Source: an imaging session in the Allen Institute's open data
# Deep visual cortex carries a trace of each picture for minutes and quiets when the mouse brakes

This mouse was impatient. It was meant to lick only when a flashing picture changed. Instead it sprinted, braked, licked and sprinted again, about 800 times in an hour. Each premature lick postponed the next change, so one picture could repeat for more than a minute and then stay away for many minutes.

That habit exposed two properties of the excitatory cells deep in its primary visual cortex. Their response to a picture took minutes to recover, a trace far longer than the task required. And their activity fell by about 40% when the mouse braked. Yet weak responses did not explain the animal's mistakes. The cells signalled missed changes at least as strongly as rewarded ones, and most misses turned out to be licks that came slightly too late.

## The circuit and the experiment

Primary visual cortex receives signals from the eye by way of the thalamus, mainly in layer 4. The larger pyramidal cells of layer 5, just beneath, send output to other cortical areas and to subcortical centres. This recording followed 214 excitatory cells in one plane 375 µm below the surface, near the expected border of those layers, in a seven-month-old male mouse. The cells made the calcium indicator GCaMP6f and were imaged 31 times a second.

One of eight natural pictures flashed for 250 ms, followed by 500 ms of grey, over and over. A lick within 750 ms of a change of picture earned water. There were 142 changes, five of them rewarded automatically, and 146 flashes were omitted without warning. The mouse had trained on other pictures and was seeing this set for the third session. Five minutes of grey screen came before and after the task, and a short film ended the session.

The mouse licked in time after 69% of changes, but also after 36% of repeats that followed a similar wait. It was using its eyes and guessing a good deal as well.

Below, "activity" means calcium events, the sharp rises in fluorescence that accompany spikes, and a cell is "active" on a flash if it has such an event. Light from the neuropil, the mesh of axons and dendrites between the cell bodies, can mimic these events and has been subtracted. Isolated spikes are often missed, so more cells fire than are counted. The median cell had two events a minute. Fluorescence began to rise about 65 ms after a picture appeared, as expected for this pathway.

## 1. A change recruits about 70% more cells

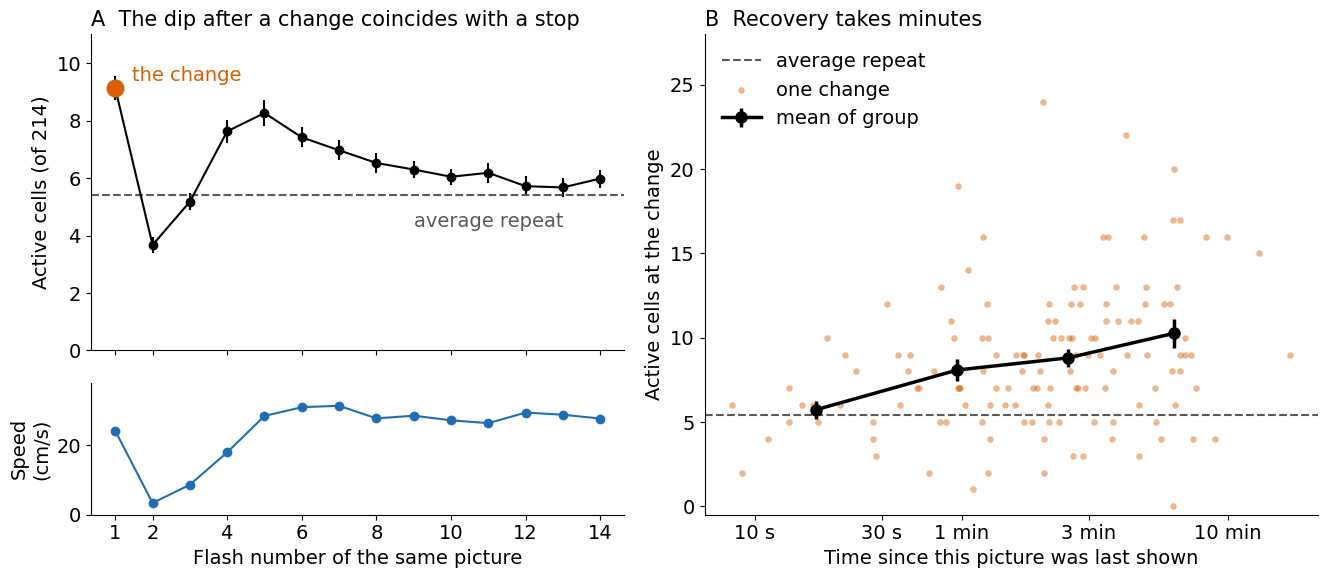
A well-repeated picture activated 5.4 cells on average. The first flash of a different picture activated 9.1 (panel A). Total activity rose 1.8-fold, and the response of the neuropil 2.3-fold. All eight pictures showed the effect. About 60 of the 214 cells responded reliably more to changes than to repeats, and only two responded less. A simple count of active cells ranked a change above a repeat 75% of the time, or 60% with only 20 random cells.

The decline that followed was not smooth. The second flash activated just 3.7 cells, fewer than a picture shown dozens of times. The fourth and fifth activated about eight, and the count settled below six by about the twelfth.

The dip mostly reflects the stop that followed a change. The mouse was at a halt for 87% of second flashes, and well-repeated pictures shown during similar stops activated only 3.8 cells. The 14 second flashes that found it running activated 7.4. The rebound also came one or two flashes sooner after unrewarded changes, when the mouse resumed running sooner.

Stronger responses to changes are a standard result in this task, usually attributed to adaptation: the synapses and cells used by one picture weaken, while those serving other pictures stay fresh. Here that weakening seems to build over about a dozen flashes, with the effects of stopping and starting, described in finding 4, laid on top.

## 2. The trace of each picture lasts for minutes

Changes were not all equal (panel B). A picture that returned within 30 seconds of its last showing activated 5.7 cells, hardly more than a repeat. After 30 to 90 seconds away it activated 8.1, and after longer absences 9.4. At least one other picture had been flashing throughout the interval, so the trace survived interference. Longer absences also held more intervening pictures, so either time or those pictures could be what erases it.

The effect belonged to the particular picture. The time since that picture was last seen predicted the response (correlation 0.31), whereas the time since some other picture was seen did not (about zero). The relation held after allowing for picture identity, the preceding picture, time in the session, running and pupil size (0.39, p < 0.001). It appeared in both halves of the session and among absences longer than a minute. It was also widespread: 62 of 80 sufficiently active cells leaned the same way, as did the neuropil.

The strongest responses came on a picture's first appearance of the day. The opening flash activated 35 cells, and the first showings of the other seven pictures averaged 18, with a wide range from 6 to 32. Five returns of already-seen pictures during those same minutes averaged 10. These few trials cannot separate freshness from early excitement (p = 0.14), and even repeats were about 40% more effective at that stage.

A published model of this task stores the previous picture in depressed synapses that recover with a time constant of 1.5 seconds (Hu and colleagues, PLoS Computational Biology, 2021). Such synapses would have forgotten everything within ten seconds, so a second, much slower process must be at work. Slow synaptic depression or a build-up of picture-specific inhibition could supply it, here or earlier in the pathway. Those are guesses. Sustained firing seems a poor candidate: events identified the picture 86% of the time during a flash, 41% late in the grey gap, and only 19 to 27% during an omission, against a chance level of 12.5%.

The mouse did not visibly benefit from the larger responses. It caught 11 of the 15 changes to recently seen pictures, and 53 of the 85 changes to pictures absent for over 90 seconds. The sample is small, but the sheer size of the response here does not appear to limit performance.

## 3. Missed changes still reach these cells

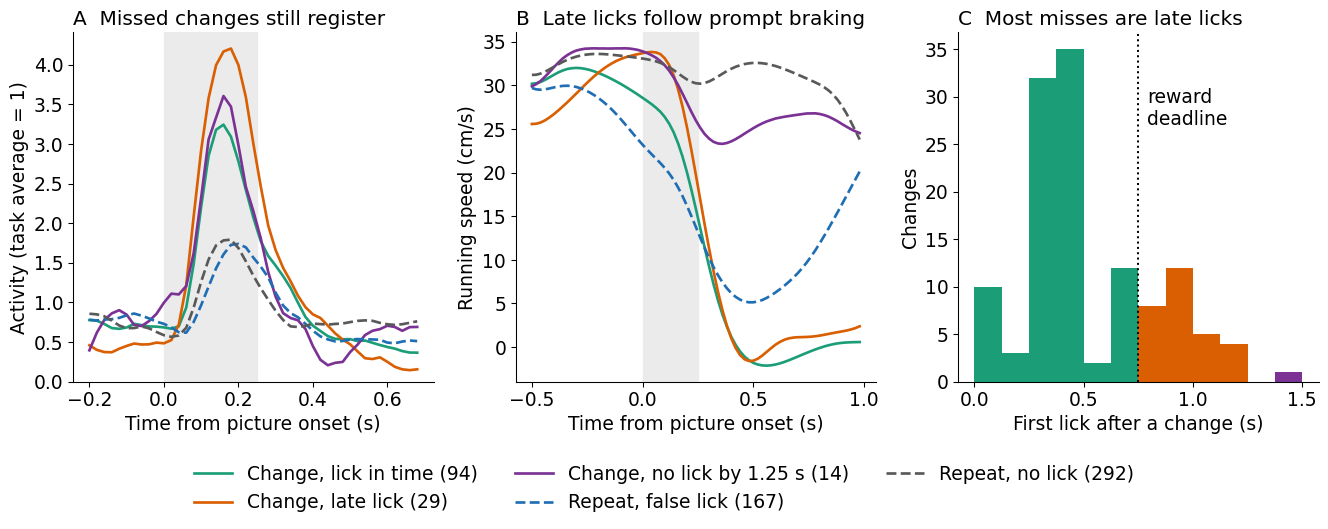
Rewarded changes activated 8.1 cells, and missed changes actually activated more, 10.4 (p = 0.002). The population identified the new picture correctly on all 43 misses. Conversely, repeats that drew a false lick activated 4.9 cells, no more than the 5.3 for repeats the mouse let pass (panel A). The full pattern across cells separated hits from misses poorly (0.55 on a scale where 0.5 is chance and 1 is perfect), and false licks from correct waiting only modestly (0.63).

The running wheel suggests why. On 29 of the 43 misses the mouse licked within half a second after the deadline (panel C), about twice the rate expected from its guessing. It had been running on 28 of those trials, and on 26 it promptly cut its speed by more than half (panel B). Equally late licks after repeats were preceded by such braking only about a tenth of the time. The animal had evidently noticed these changes. It halted as quickly as on hits, but held back its lick until about the next flash. The usual sequence was a cortical peak at about 160 ms, braking from about 200 ms, and on successful trials a lick at about 380 ms.

Success went with what the legs were already doing. The mouse earned water on 84% of changes that arrived while it was slowing, but on 57% of those that arrived while it was speeding up (p < 0.01). The difference remained without 11 hits that were too fast to be true reactions. False licks, likewise, tended to follow slowing that had begun before the flash. Slowing also quiets these cells, and allowing for running removed about half of their extra response on misses.

The likely account is that a visual signal meets an ongoing run-and-lick rhythm somewhere downstream, and the phase of that rhythm helps decide whether the tongue arrives in time. Only 14 changes drew no lick within 1.25 seconds, and they still activated about ten cells. They are too few to exclude a modest sensory weakness on true lapses.

## 4. Braking suppresses activity, but rest does not

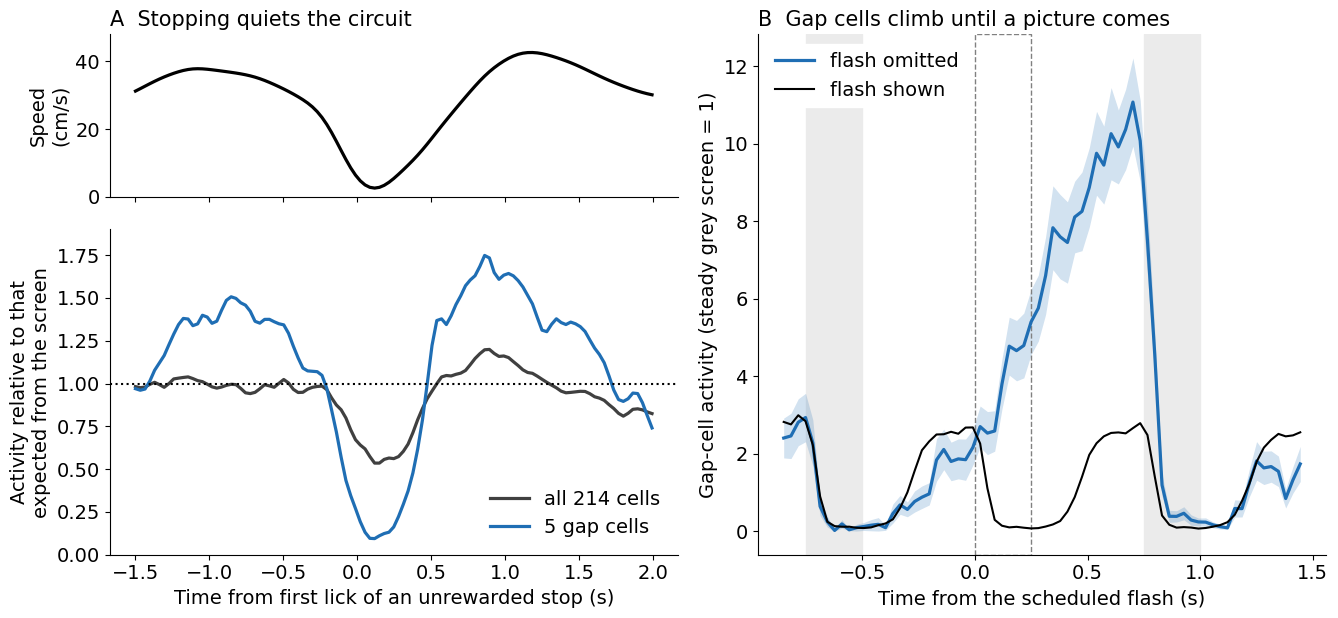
In 686 unrewarded stops, the mouse dropped from about 37 to 3 cm/s and was back at full speed a second later. During the stop, population activity fell to 57% of what the pictures on the screen would otherwise have evoked (95% interval 51 to 65%). As the mouse accelerated again, it overshot slightly, to 114% (panel A). Times shifted at random gave values between 88 and 112%. Of the 144 more active cells, 120 were quieter in the stop than in the restart. The dip deepened during the session, from 85% of expectation in the earliest quarter of stops to between 40 and 56% thereafter.

Slowing mattered more than licking. In about 500 partial slowdowns with no lick, activity still fell to 77%. In about 100 lick bouts begun from a standstill, it did not fall at all. Movement of the brain is an unlikely cause, although shifts in depth were not measured. The dip was no deeper when the tissue slid further sideways, and large, unmistakable calcium transients also became rarer, falling to 61%.

Running is known to strengthen visual responses in mouse cortex (for example Pakan and colleagues, eLife, 2016), but a rule of "faster means more" fails here. During the three and a half minutes of sustained stillness in the task, activity stood at 134% of expectation, against 101% during running. The excess came largely from the five bursting cells of finding 7. Without them, rest and running were nearly equal, at 107 and 104%. Suppression went with the act of stopping, not with being still.

A brief withdrawal of movement-related drive, from the thalamus or from neuromodulators such as acetylcholine, could produce this pattern. The pupil narrowed by about 6% in area during stops and reached its minimum shortly after the neural dip. The session therefore cannot separate a motor signal from a rapid swing in arousal.

## 5. Five cells fire when the picture is absent

Eight cells, about 4% of the population, became reliably more active when a flash was omitted. Five of them, here called gap cells, produced two thirds of all activity late in an omission and accounted for the whole net rise. The same five emerged from odd and even omissions separately. The two most dependable fired on 65% and 68% of omissions.

Pictures silenced them (panel B). Relative to their activity on a steady grey screen, they fell to a tenth during a flash and recovered to 2.6 times that level by the end of an ordinary gap. When the next flash failed to come, they kept climbing to about 11 times. The returning picture shut them off within roughly 100 ms. They were also exceptionally sensitive to behaviour, falling to 17% of their expected activity during stops. Their omission response was more than twice as large when the mouse ran as when it stood still.

It is tempting to say that these cells report a broken prediction. But their climb began before the flash was due, so an omission mostly allowed an existing ramp to continue. After the last flash of the task, a single observation, they surged and then subsided within about three seconds. The simplest guess is a rebound from visual inhibition, scaled by the animal's movement. Because the rhythm of the flashes never varied, a learned anticipation of the next one remains possible.

Earlier imaging in this task found such ramps in inhibitory VIP cells, but not prominently in excitatory cells of the upper layers (Garrett and colleagues, eLife, 2020). Electrode recordings have since found ramping cells that are off during pictures and commoner in deep layers (Nitzan and Buzsáki, Science Advances, 2025). This session agrees, and shows how few cells can generate what looks like a population's response to omission.

## 6. A few steady cells keep the picture legible

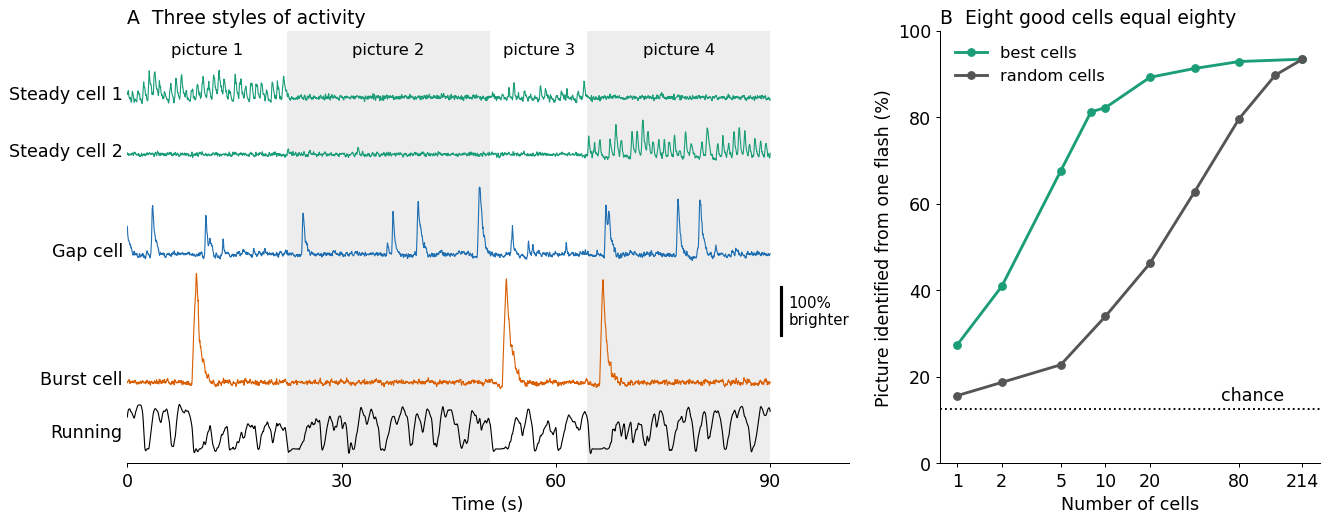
Most cells had preferences. In all, 152 (71%) distinguished among the pictures, and 89 of those gave more than half their best response to only one. But the typical selective cell answered just 6% of the repeats of its best picture. Only about a dozen cells answered more than half.

These steady cells behaved like metronomes (panel A). The best showed a fluorescence rise on 97% of 458 repeats of its picture and on 3% of other flashes. Through a run of 88 flashes its response did not shrink at all, averaging 25% above baseline on the first ten and 27% on the last ten. It was exceptional in this, since five other steady cells tested in long runs lost roughly 25 to 40% of their response after 40 repeats.

Such cells carried a large share of the information (panel B). On trials not used to learn the code, a single flash could be identified 93% of the time from the fluorescence of all 214 cells, against 12% with shuffled labels. The eight most informative cells achieved 81%, matching 80 cells picked at random. They were not indispensable, since the remaining cells still reached 89%. Accuracy was also 89% after more than 40 repeats.

The circuit thus conveys two messages at once. Which cells fire says what is on the screen, and how many join in gives a rough hint of how long it has been away. One plausible mechanism is a threshold. Cells whose inputs closely match a picture keep firing after those inputs weaken, whereas loosely matched cells fire only when the inputs are fresh. The quiet cells were mostly capable of responding: 40 of the 62 with no picture preference followed the film reliably.

## 7. Large bursting cells occupy one side of the field

Five other cells produced rare, enormous transients, typically 170 to 220% above baseline and at most about 350% (panel A). Each did so only one to five times a minute, yet together they supplied 23% of all activity in the task. Three of them burst four to five times as often at rest as during running, which accounts for much of the high activity during stillness. A fourth showed a weaker bias and the fifth none.

Their cell bodies were 15 to 16 µm across, against a median of 13 µm. All five, and four of the five gap cells, lay in the same half of the field. Cells in that half were slightly larger and typically 3.4 times as active, although changes boosted both halves. My guess is that the plane cuts obliquely from layer 4 into layer 5, and that the giant transients are spike bursts in layer 5 pyramidal cells. No anatomy confirms this.

Picture preference had no comparable geography. Cells 15 to 60 µm apart were no more alike in their preferences than cells over 200 µm apart (p = 0.37). Shared fluctuations from flash to flash were weak and declined gently, from a correlation of about 0.03 at 15 to 30 µm to 0.01 beyond 200 µm. That fits the intermingled preferences long known in mouse visual cortex, with a slight common drive laid over them.

## What one session can say

These are correlations from one plane in one mouse with an unusual style of working. They cannot show whether the slow trace is made in this cortex or inherited, or whether it depends on the pictures being fairly new. They do show that responses here depend on the picture, on how long that picture has been away, and on whether the animal is braking. When the mouse failed to earn its water, it was usually because it licked late, and not because these cells had missed the change.

